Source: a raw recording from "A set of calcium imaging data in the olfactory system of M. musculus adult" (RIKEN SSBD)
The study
In vivo two-photon GCaMP imaging of the adult mouse olfactory system (sensory neurons, their axon terminals in glomeruli, mitral/tufted cells), comparing activity during nasal airflow and during odors at several dilutions.

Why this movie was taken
It is one trial of a series pairing benzaldehyde or valeraldehyde with periodic or continuous airflow. Here: olfactory bulb, mitral/tufted cells (dendrites in glomeruli, inferred), benzaldehyde 1:100, continuous airflow in place of sniff pulses (both read from file labels); the odor itself may be pulsed. GCaMP variant is not recorded. Both panels show the same 509 x 24 µm strip (0.66 µm per displayed pixel, enlarged 3x). Top: gray fluorescence, lightly smoothed. Bottom: dF/F against the 47-52 s mean, 4 µm blur; black no change, red +30%, yellow +80%, white +150% or more, blue -25%, cyan -50%. 207 frames, 0.106 s apart, each the mean of 3 scans, cover 47.0-68.8 s of a 76 s recording. Odor onset is not recorded; about 54 s is inferred from other trials. No motion or bleaching correction, and detector offset is not subtracted. The strip is narrow, so structures are cut off.

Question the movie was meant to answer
Does fluorescence along this strip change around the odor period under continuous airflow, and if so where, when and in which direction?

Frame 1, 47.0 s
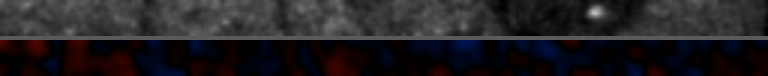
Mitral and tufted cells are the output neurons of the olfactory bulb, and here their GCaMP-filled dendrites are probably being imaged inside glomeruli. Each glomerulus collects axons from sensory neurons that share one odorant receptor. These axons excite the dendritic tufts with glutamate, calcium enters, and GCaMP brightens. Local interneurons inhibit both the axon terminals and the tufts, so an odor can raise calcium in some glomeruli and lower it below resting level in others. Sensory neurons also respond to airflow pressure in other work, and sniffing normally packages input into pulses. Continuous flow removes that rhythm, so the trial asks what benzaldehyde does to output neurons under steady nasal drive.

The strip crosses several hazy patches of neuropil, some about 90 µm wide and separated by thin dark seams, which fits neighboring glomeruli. A wider dim zone could be a blood vessel or a gap between glomeruli. It holds one compact bright spot roughly 10 µm across, perhaps a cell body or a thick dendrite.

The dendrites appear to be at rest: weak rises and falls are mixed in small patches that do not follow glomerular outlines, as expected from noise. This frame lies within the reference period, so "rest" means activity under ongoing airflow, not silence.

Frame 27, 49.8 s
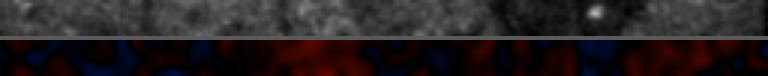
Output-neuron dendrites within single glomeruli are probably rising and falling together before the odor, on top of the noise. One patch about 50 µm wide, bounded by a dark seam on one side, brightens as a unit near 48.0 s, is slightly below its mean from 48.4 to 49.3 s, and brightens again at 49.8 s. The neuropil beyond the dim zone is raised at 47.4 s, dips at 48.2-48.3 s and is slightly raised again now. The earlier view that fluctuations ignore glomerular outlines therefore needs correcting.

The two patches rise together now, but the far one dipped at 48.2 s while the 50 µm patch was still raised, and neighboring neuropil changes little, which argues against tissue movement as the sole cause. Sister mitral and tufted cells share sensory input, and in other work gap junctions, glutamate spillover and bursting external tufted cells synchronize them. Any of these could act here, driven by steady airflow or arising spontaneously. The changes are weak, under about 10% averaged over a patch, and precede the inferred odor onset, so later odor responses must exceed them.

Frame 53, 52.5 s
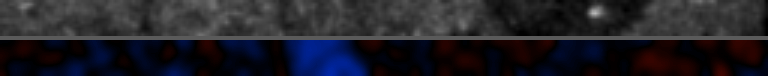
Output-neuron dendrites in one probable glomerulus have lost calcium signal within about 0.3 s. The 50 µm patch that had been rising and falling as a unit is about 12% below its reference mean at 52.5 s, locally about 16%, after being near it at 52.1-52.2 s. Its fluorescence visibly dims, and the drop stops sharply at the dark seam while adjoining neuropil barely changes. Such confinement argues for a glomerulus-specific loss of drive rather than movement or bleaching.

Periglomerular inhibition of the tufts, or of the axon terminals feeding them, could remove airflow-driven excitation. A pause in a spontaneous burst is another possibility, since this patch was still raised at 51.1 s. The drop precedes the inferred odor onset of 54 s, so either benzaldehyde arrived earlier or this is ongoing activity; only persistence can help decide.

The weak dip along nearly the whole strip at 50.7 s may instead be movement or brightness drift. The far patch falls at 50.2 s while this one stays raised, weakening the case for coupling between them.

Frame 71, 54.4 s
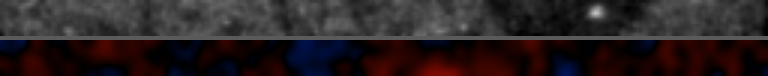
The output-neuron dendrites that lost calcium at 52.5 s regained it within about 0.3 s, so that drop now looks like the trough of an ongoing fluctuation rather than lasting, odor-evoked inhibition. The 50 µm glomerular patch is near its mean at 52.8 s, up to about 10% above it by 53.2-53.5 s, briefly about 7% below at 53.7 s, near it again at 53.8-54.1 s and weakly below at 54.4 s. Irregular bursts of shared excitation, alternating with inhibition or pauses, could produce this under steady airflow.

The adjoining neuropil, about 95 µm wide and reaching the dim zone, behaves differently. It stays within a few percent of its mean until 54.3 s, then rises at 54.4 s by about 5% on average and 15% locally, as its neighbor falls. This may be the start of benzaldehyde-driven excitation, since it coincides with the inferred onset. However, it is only slightly above earlier fluctuations, and weak increases elsewhere suggest some brightness drift or movement. A sustained, growing signal confined to this patch would support an odor response.

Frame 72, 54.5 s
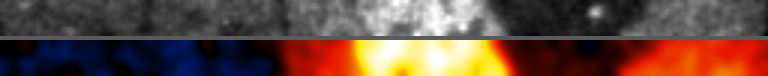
The output neurons have now been strongly excited, almost certainly by the odor. Within one 0.1 s frame, dendritic calcium in the patch next to the dim zone jumps from about 5% above reference to about 80-150%, and its neuropil brightens directly. The 50 µm patch beside it swings from slightly below its mean to roughly 25-30% above, and the neuropil beyond the dim zone to about 35-40%.

Benzaldehyde probably reached several receptor types at once, so their axons released glutamate in a nearly synchronous volley; tuft depolarization and spiking would then admit calcium. A pressure step from odor switching could contribute but does not explain the pattern: in sister trials with valeraldehyde under the same airflow, the first patch is again excited, whereas the neuropil beyond the dim zone dips. The response is wider than the single patch my last note anticipated.

Neuropil on the other side of the dark seam dips only about 4%, barely beyond earlier fluctuations, so lateral inhibition there is unproven. This sharp boundary and the unmoved bright spot argue against movement, while the faint rise in the dim zone may be out-of-focus light.

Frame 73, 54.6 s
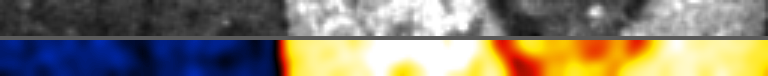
Excitation has recruited the output neurons across all the neuropil from the dark seam through the far patch, consistent with receptor types of differing benzaldehyde sensitivity crossing threshold about one frame apart. The patch beside the dim zone led and now exceeds 150% across much of its width. The 50 µm patch and the far neuropil climb from roughly 30-50% to over 100% in 0.1 s, as glutamate release and dendritic spiking probably build.

The dim zone also jumps, from near zero to about 40-80%, and its neuropil texture emerges between darker borders. Because it rises least along those borders, scattered light from neighbors cannot explain it all; my vessel-or-gap reading now looks wrong, and it probably contains responding dendrites.

Across the seam, the broad dip deepens slightly to about 10-20% below reference. Its opposite sign and sharp edge favor interneuron-mediated inhibition or lost airflow drive, but persistence must distinguish this from earlier fluctuations.

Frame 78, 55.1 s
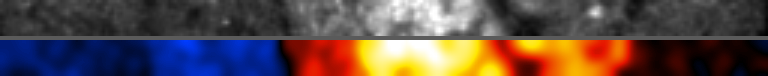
The output neurons shared a nearly common onset but now diverge, so each glomerulus probably sets the duration of its own response. Dendrites in the far patch fall from over 100% above reference at 54.7 s to near zero at 55.1 s. So quick a loss suggests that excitation stopped abruptly, through feedback inhibition of tufts or axon terminals or the end of a brief odor pulse, while calcium was pumped out. The 50 µm patch falls to about 30%, but its neighbor beside the dim zone stays near 100-150%, which a common end of input alone does not easily explain; stronger receptor drive or weaker inhibition could sustain it.

Dendrites in the dim zone peak later, above 150% in places around 54.8 s, then decline, strengthening the case that they respond themselves.

Across the seam, suppression separates into two neighboring patches: the nearer deepens to about 25% below reference, while the farther one partly recovers after 54.8 s. This persistence favors glomerulus-specific inhibition or lost airflow drive over baseline fluctuation.

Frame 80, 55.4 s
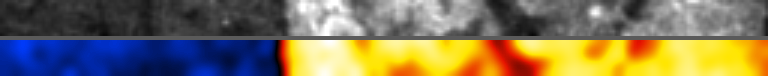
Output neurons have fired a second burst, so the falls I took at 55.1 s for the end of their responses were pauses between bursts. Dendritic calcium in the 50 µm patch jumps from about 25-45% to roughly 80% above reference at 55.3 s and exceeds 100% at 55.4 s. The far patch first dips about 5% below reference, then leaps to around 95% in one frame; the dim zone rises with it.

The patch beside the dim zone instead declines to about 85%, with no matching rebound. The second burst follows the first by about 0.7 s, close to the interval of artificial sniffs in this series, although no such rhythm preceded the odor under the same airflow. The odor is therefore probably arriving in pulses, which mitral and tufted cells can follow at much higher rates [PMC9145232]. In sister trials with valeraldehyde the non-rebounding patch does burst repeatedly, so it can follow pulses; here benzaldehyde may drive it too strongly, through receptor adaptation, depolarization block or calcium near its limit.

Across the seam, dendrites stay about 10-15% below reference; the farther patch deepens as the burst rises while the nearer partly recovers.

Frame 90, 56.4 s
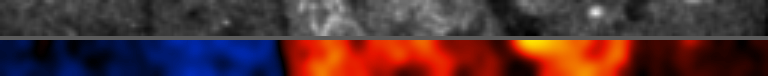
The output neurons have fired a third burst, about 0.6 s after the second, so an imposed rhythm now looks likely. Dendritic calcium falls to about 35% above reference in the 50 µm patch and 10% in the far patch by 55.7-55.8 s. Both then climb within two frames and peak together at 56.0 s, near 120% and 135%, with the dim zone reaching its crest at the same time or one frame later. By 56.4 s the far patch is back near 10%. Odor arriving in regular pulses is the simplest cause, because this clock was absent before the odor.

The patch beside the dim zone instead declines steadily to about 25% without a burst. Since its calcium is now well below its peak, being near its limit cannot explain the missing rhythm; adaptation of its receptor neurons, which other work finds under strong or prolonged odor [PMC4585128], or slow inhibition could.

Across the seam, the farther suppressed patch follows the bursts: it deepens to about 15% with them and nears reference between them. The nearer patch stays low and is deepest about 0.2 s after each peak. This fits lateral inhibition, or opposite responses to one rhythm, though the changes are small.

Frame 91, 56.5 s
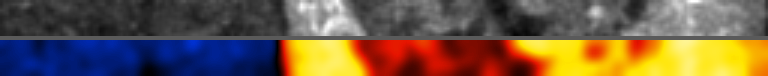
The output neurons are firing a fourth burst, on the same clock of about 0.6 s. Within one frame, dendritic calcium in the 50 µm patch climbs from about 35% to over 90% above reference, and the far patch leaps from about 10% to roughly the same level. Both rise in the same frame, as expected if one external trigger, most simply a pulse of odor, drives the receptor neurons of both glomeruli. Any difference in their onset is at or below the 0.1 s frame time and not consistent enough to assign to local circuits.

Dendrites in the patch beside the dim zone instead fall further, to about 20%, which rules out a general brightness change and suggests adaptation or active inhibition. In the dim zone, the compact bright spot gains less than the dendrites around it, as a cell body or thick process might.

Across the seam, the farther suppressed patch again deepens with the burst, from about 5% to 12% below reference, while the nearer changes little.

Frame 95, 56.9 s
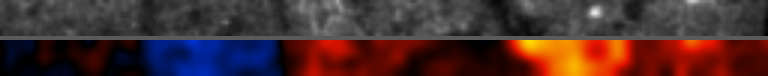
The fourth burst has ended: the output neurons peak together at about 56.6 s, then lose excitation at glomerulus-specific rates. Dendritic calcium falls from roughly 110% above reference to about 17% in the 50 µm patch, and from roughly 135% to about 18% in the far patch. The dim zone still holds about 50%, with a sharp edge where the far patch begins. Since the sensor is presumably the same, its incomplete fall suggests prolonged firing or weaker inhibition, and supports a separate glomerulus there.

Dendrites beside the dim zone keep drifting toward reference, now about 10% above it, so their response is nearly over.

Across the seam, the farther patch stays suppressed through the burst, then returns to reference within one frame at 56.8 s, as the nearer deepens to about 17% below. That release fits inhibition tied to the burst, whereas the nearer patch's later trough suggests another inhibitory source or a delay. One odor-pulse rhythm acting oppositely on different glomeruli remains possible.

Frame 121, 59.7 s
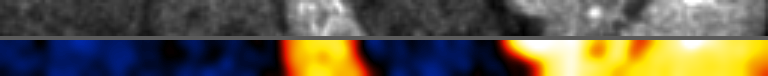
The output neurons keep responding in regular bursts, while the glomerulus that responded first moves from excitation into suppression. Five more bursts peak near 57.2, 57.8, 58.4, 59.0 and 59.6 s. Dendritic calcium in the 50 µm patch reaches about 85-95% above reference in each and falls almost to reference between them; the far patch reaches about 120-130% and falls to about 10-20%. Breathing or intrinsic bursting would hardly keep so exact a beat, which sister trials with either odor repeat, so pulsed odor is the best explanation. In the dim zone the peaks stay near 120% while the troughs climb from about 50% to about 75%, so a sustained excitation builds beneath its bursts.

Dendrites beside the dim zone reach reference at about 57.5 s and are about 10% below by 59.3 s, so their response was reversing, not simply ending. Adaptation of odor input alone need not go below reference; added inhibition or lost airflow drive could.

The farthest patch across the seam is suppressed at every burst and rises to about 10% above reference between bursts from 57.5 s on. This repeated opposition argues against bleaching. Lateral inhibition could cause it, but other work finds that suppressed output neurons usually also lose glutamate input [PMC8059884], so reduced sensory release is as plausible.

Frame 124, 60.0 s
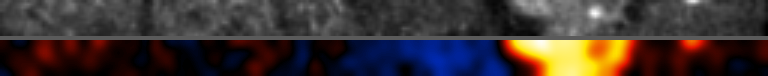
Output neurons in the 50 µm and far glomerular patches are in the trough after the ninth burst. Dendritic calcium in both roughly halves each frame, from about 75-100% above reference at 59.7 s to near zero and 6% by 60.0 s. So fast a fall suggests that excitation ended abruptly and calcium was cleared. The dim zone keeps the rhythm but on a raised floor: it falls from about 120% to 75% at 59.9 s and is already back near 95% at 60.0 s, while its neighbors are still silent. Sustained drive interrupted by brief inhibition after each burst would do this. A small bright structure at the far patch's edge stays about 35% above reference, as slower-clearing calcium in a cell body or thick dendrite might.

Across the seam, the farther patch swings from about 10% below reference to about 14% above by 59.9 s, while the nearer deepens to about 12% below at 59.8 s and recovers at 60.0 s. Staggered release from inhibition fits, but opposite responses to one rhythm also could. Dendrites beside the dim zone remain about 10% below, so their suppression does not depend on the neighboring bursts continuing.

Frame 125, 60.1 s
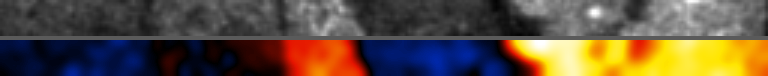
The output neurons in the 50 µm and far patches are starting a tenth burst, about 0.6 s after the ninth. Within one frame, dendritic calcium rises from near zero to about 85% above reference across most of the far patch, but only to about 40% in the 50 µm patch. A shared odor pulse probably times both. A single rising frame cannot tell whether the 50 µm patch is responding less or merely slightly later.

Dim-zone dendrites, already near 100%, gain little in this frame, while those beside it stay about 10% below reference. The burst therefore bypasses the suppressed glomerulus almost completely, so steady inhibition or adapted input may block it there.

Across the seam, the farther patch swings from about 5% above reference to about 5% below in the same frame, while the nearer changes little. This opposition fits burst-linked inhibition, but frames this far apart cannot separate it from one rhythm acting oppositely; a small focus shift could add to the weak dip.

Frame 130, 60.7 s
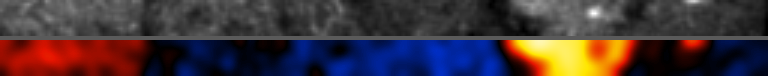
The output neurons in the 50 µm and far patches complete their tenth burst, again about 0.6 s after the last. Dendritic calcium peaks together at 60.2 s, near 90% above reference in the 50 µm patch and about 130% in the far patch. It is at or slightly below reference by 60.7 s, so excitation ends quickly in both. Dim-zone dendrites crest with them near 125%, dip to about 75% at 60.4 s and are rising again to almost 90% by 60.7 s, so their activity bursts too but outlasts each burst.

Across the seam, the farther patch flips from about 8% below reference at 60.2 s to about 10% above at 60.4 s, reaching roughly 20% by 60.7 s. Because the dim zone is still active, its activity alone cannot be what suppresses this patch. Release from burst-linked inhibition, perhaps with rebound, fits, as does a glomerulus whose own input is reduced by each odor pulse. The nearer patch dips to about 12% below as the farther rises, then mostly recovers, so it may receive inhibition from that neighbor or lag behind the burst. Dendrites beside the dim zone remain about 10-15% below reference.

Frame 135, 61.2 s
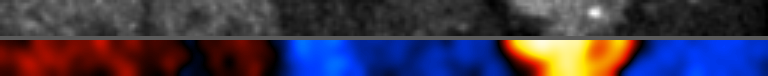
The bursts have stopped: the next, due near 60.8 s, appears in no glomerulus, so the odor pulses have probably ended. Sister trials also stop after ten bursts. The two bursting glomeruli now fall into suppression. Dendritic calcium in the 50 µm patch sinks over about 0.4 s from roughly 15% to 27% below reference, twice as deep as its 52.5 s dip, and the far patch from about 10% to 22% below. The small structure at the far patch's edge loses its lingering signal more slowly, falling below reference only at about 60.9 s, as expected if it clears calcium late. Spike after-hyperpolarization, feedback inhibition or, in the far patch, lost airflow drive could silence the resting activity included in the reference.

Dim-zone dendrites settle at a steady level of about 95% above reference, so general dimming is excluded. With the pulses over, odorant lingering on their receptors or self-sustained excitation must hold them up.

Across the seam, the nearer patch rises to about 5% above reference, while the farther fades from about 20% to 15%. Release from burst-linked inhibition could lift the nearer one late, but the farther's decline despite its neighbors' silence suggests a transient rebound or adaptation.

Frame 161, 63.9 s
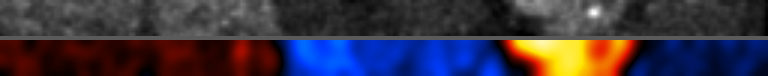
Output neurons stay in a steady post-burst state: one glomerulus remains strongly active, two are suppressed, and one recovers. Dendritic calcium in the 50 µm patch holds about 25-30% below reference throughout, with no burst. Spike after-hyperpolarization, which I offered earlier, is probably too brief to explain this. Lost airflow drive is also unlikely here, since in a sister trial airflow pulses alone barely move this patch; lasting inhibition, or loss of the spontaneous activity it showed before the odor, fits better.

Dendrites in the far patch instead recover gradually, from about 20% to 7% below reference, as expected if inhibition wanes or input returns. They do so while adjoining dim-zone dendrites decline only from about 95% to 85% above, so that activity does not simply suppress its nearest neighbor. Calcium cleared within about 0.3 s in the bursting glomeruli, so the dim zone probably keeps firing. In sister valeraldehyde trials it is near reference by this time, so this persistence needs benzaldehyde, either lingering at its receptors or having started self-sustaining excitation.

Dendrites beside the dim zone partly recover to about 8% below by 62.1 s, then sink again to about 17%. Across the seam, the farther patch fades as the nearer rises, leaving both about 10% above reference.

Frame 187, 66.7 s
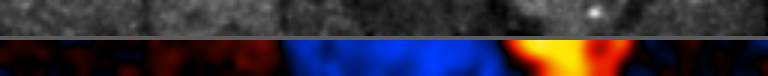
The two suppressed groups of output neurons now part ways, so each glomerulus probably controls its own recovery. Dendritic calcium in the 50 µm patch, the more suppressed one at 63.9 s, climbs slowly from about 25% to 15-20% below reference, as waning inhibition or returning spontaneous activity would allow. An arched process, probably a dendrite, becomes distinct again within it from about 65 s, recovering at nearly the same rate as the neuropil around it. Dendrites beside the dim zone instead stay just under 20% below or sink slightly, so a single shared source of inhibition is unlikely to explain both.

Far-patch dendrites reach reference by 65.0 s, rise weakly above it near 65.7 s and settle back, with no visible burst. Dim-zone dendrites decline smoothly from about 85% to 65-70% above reference, so whatever sustains them is fading over several seconds, far more slowly than calcium cleared between bursts. Across the seam, the weak elevation fades, the farther patch nearly reaching reference while the nearer stays slightly above.

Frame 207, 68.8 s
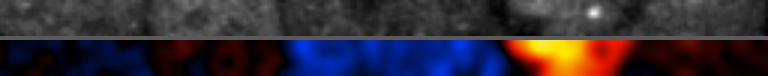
The output neurons are still in their divided post-burst state as the movie ends, about 14 s after response onset. Dim-zone dendrites have declined further, to about 55-60% above reference on average, but remain the only strongly active group, more than 8 s after the last burst. Those beside them stay about 13-18% below, under lasting inhibition or reduced airflow drive. Far-patch dendrites sit about 5% above reference without bursting, and both patches across the seam are within a few percent of it.

Recovery of the 50 µm patch has continued unevenly. Its dendrites are about 20% below reference at 66.9 s, mostly 8-15% below from 67.1 s, within about 5% at 68.4-68.5 s, and back to 15% below by 68.8 s. That lift stops at the patch's own borders, so it may be a return of the pre-odor shared fluctuations, though one brief rise cannot establish this.

Fluorescence therefore does change under continuous airflow, in opposite directions and with different durations in neighboring glomeruli. Odor pulses probably ended near 60.4 s, when all bursting stopped, but without a recorded offset, lingering odorant and self-sustained activity in the dim zone cannot be separated.

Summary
Mitral and tufted cells, the bulb's output neurons, receive receptor-specific excitation in glomeruli, where interneurons can inhibit their tufts or the incoming axons. Here their dendrites fluctuated by about 10% or less until about 54.4 s, sometimes as whole patches. At 54.5–54.6 s, dendrites from the seam through the far patch were excited almost together, the patch beside the dim zone leading and exceeding 150% above reference. Two patches across the seam dipped 10–20%.

The responses then diverged. The 50 µm and far patches fired ten regular bursts about 0.6 s apart until 60.2 s, then fell 20–30% below reference by 61.2 s; the far patch recovered by 65.0 s, the 50 µm patch only partly. The dim zone followed the same beat on a rising floor, then kept a steady elevation that decayed from about 95% to 55–60% by 68.8 s. The first responder decayed almost without rhythm, crossed reference at about 57.5 s and stayed 10–20% below. Each glomerulus thus probably shapes one pulsed input through its own receptor drive, adaptation and local inhibition, although glomerular identity is inferred from neuropil outlines.

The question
The movie answers where, when and in which direction clearly. Against the 47–52 s baseline, fluorescence rises from 54.5 s across the neuropil on one side of the seam and falls weakly on the other (54.6 s). At 56.5 s two patches and the dim zone are strongly active while the first responder fades; at 60.7 s and 68.8 s excitation and suppression sit side by side. Opposite signs, sharp borders and a shift of the bright spot under about 1 µm argue against movement or bleaching as the main cause. A second benzaldehyde trial repeats the pattern, and valeraldehyde under the same airflow changes it (the far patch dips, and the first responder bursts throughout), so odor rather than a pressure step probably sets it. Odor times are still unrecorded, and unsubtracted detector offset makes percentages unreliable for comparing patches.

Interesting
1. Ten bursts come about 0.6 s apart, start with the response and stop together, in sister trials too, and the airflow alone shows no such rhythm before the odor. Pulsed odor delivery is therefore far likelier than breathing or local circuits. Record odor concentration and nasal pressure, and repeat with odorless pulses.

2. The farther patch across the seam dips at each burst and rises between them, reaching about 20% above reference at 60.7 s. The opposition is clear; its mechanism is not. It also occurs with valeraldehyde, when the far patch does not burst, so that neighbor is not required. Strong lateral inhibition is scarce in other work [PMC6367436], and suppressed glomeruli usually lose glutamate input [PMC8059884]. Image glutamate and calcium together, then silence interneurons.

3. The first responder ends suppressed and hardly follows the pulses, though it follows valeraldehyde pulses, while dim-zone dendrites outlast the bursts by more than 8 s with benzaldehyde only. Strong drive may adapt receptors or recruit lasting inhibition; lingering odorant or self-sustained firing could maintain the dim zone. The divergence is clear, the explanations are guesses. Image axon terminals and dendrites together with a measured odor offset, varying concentration.

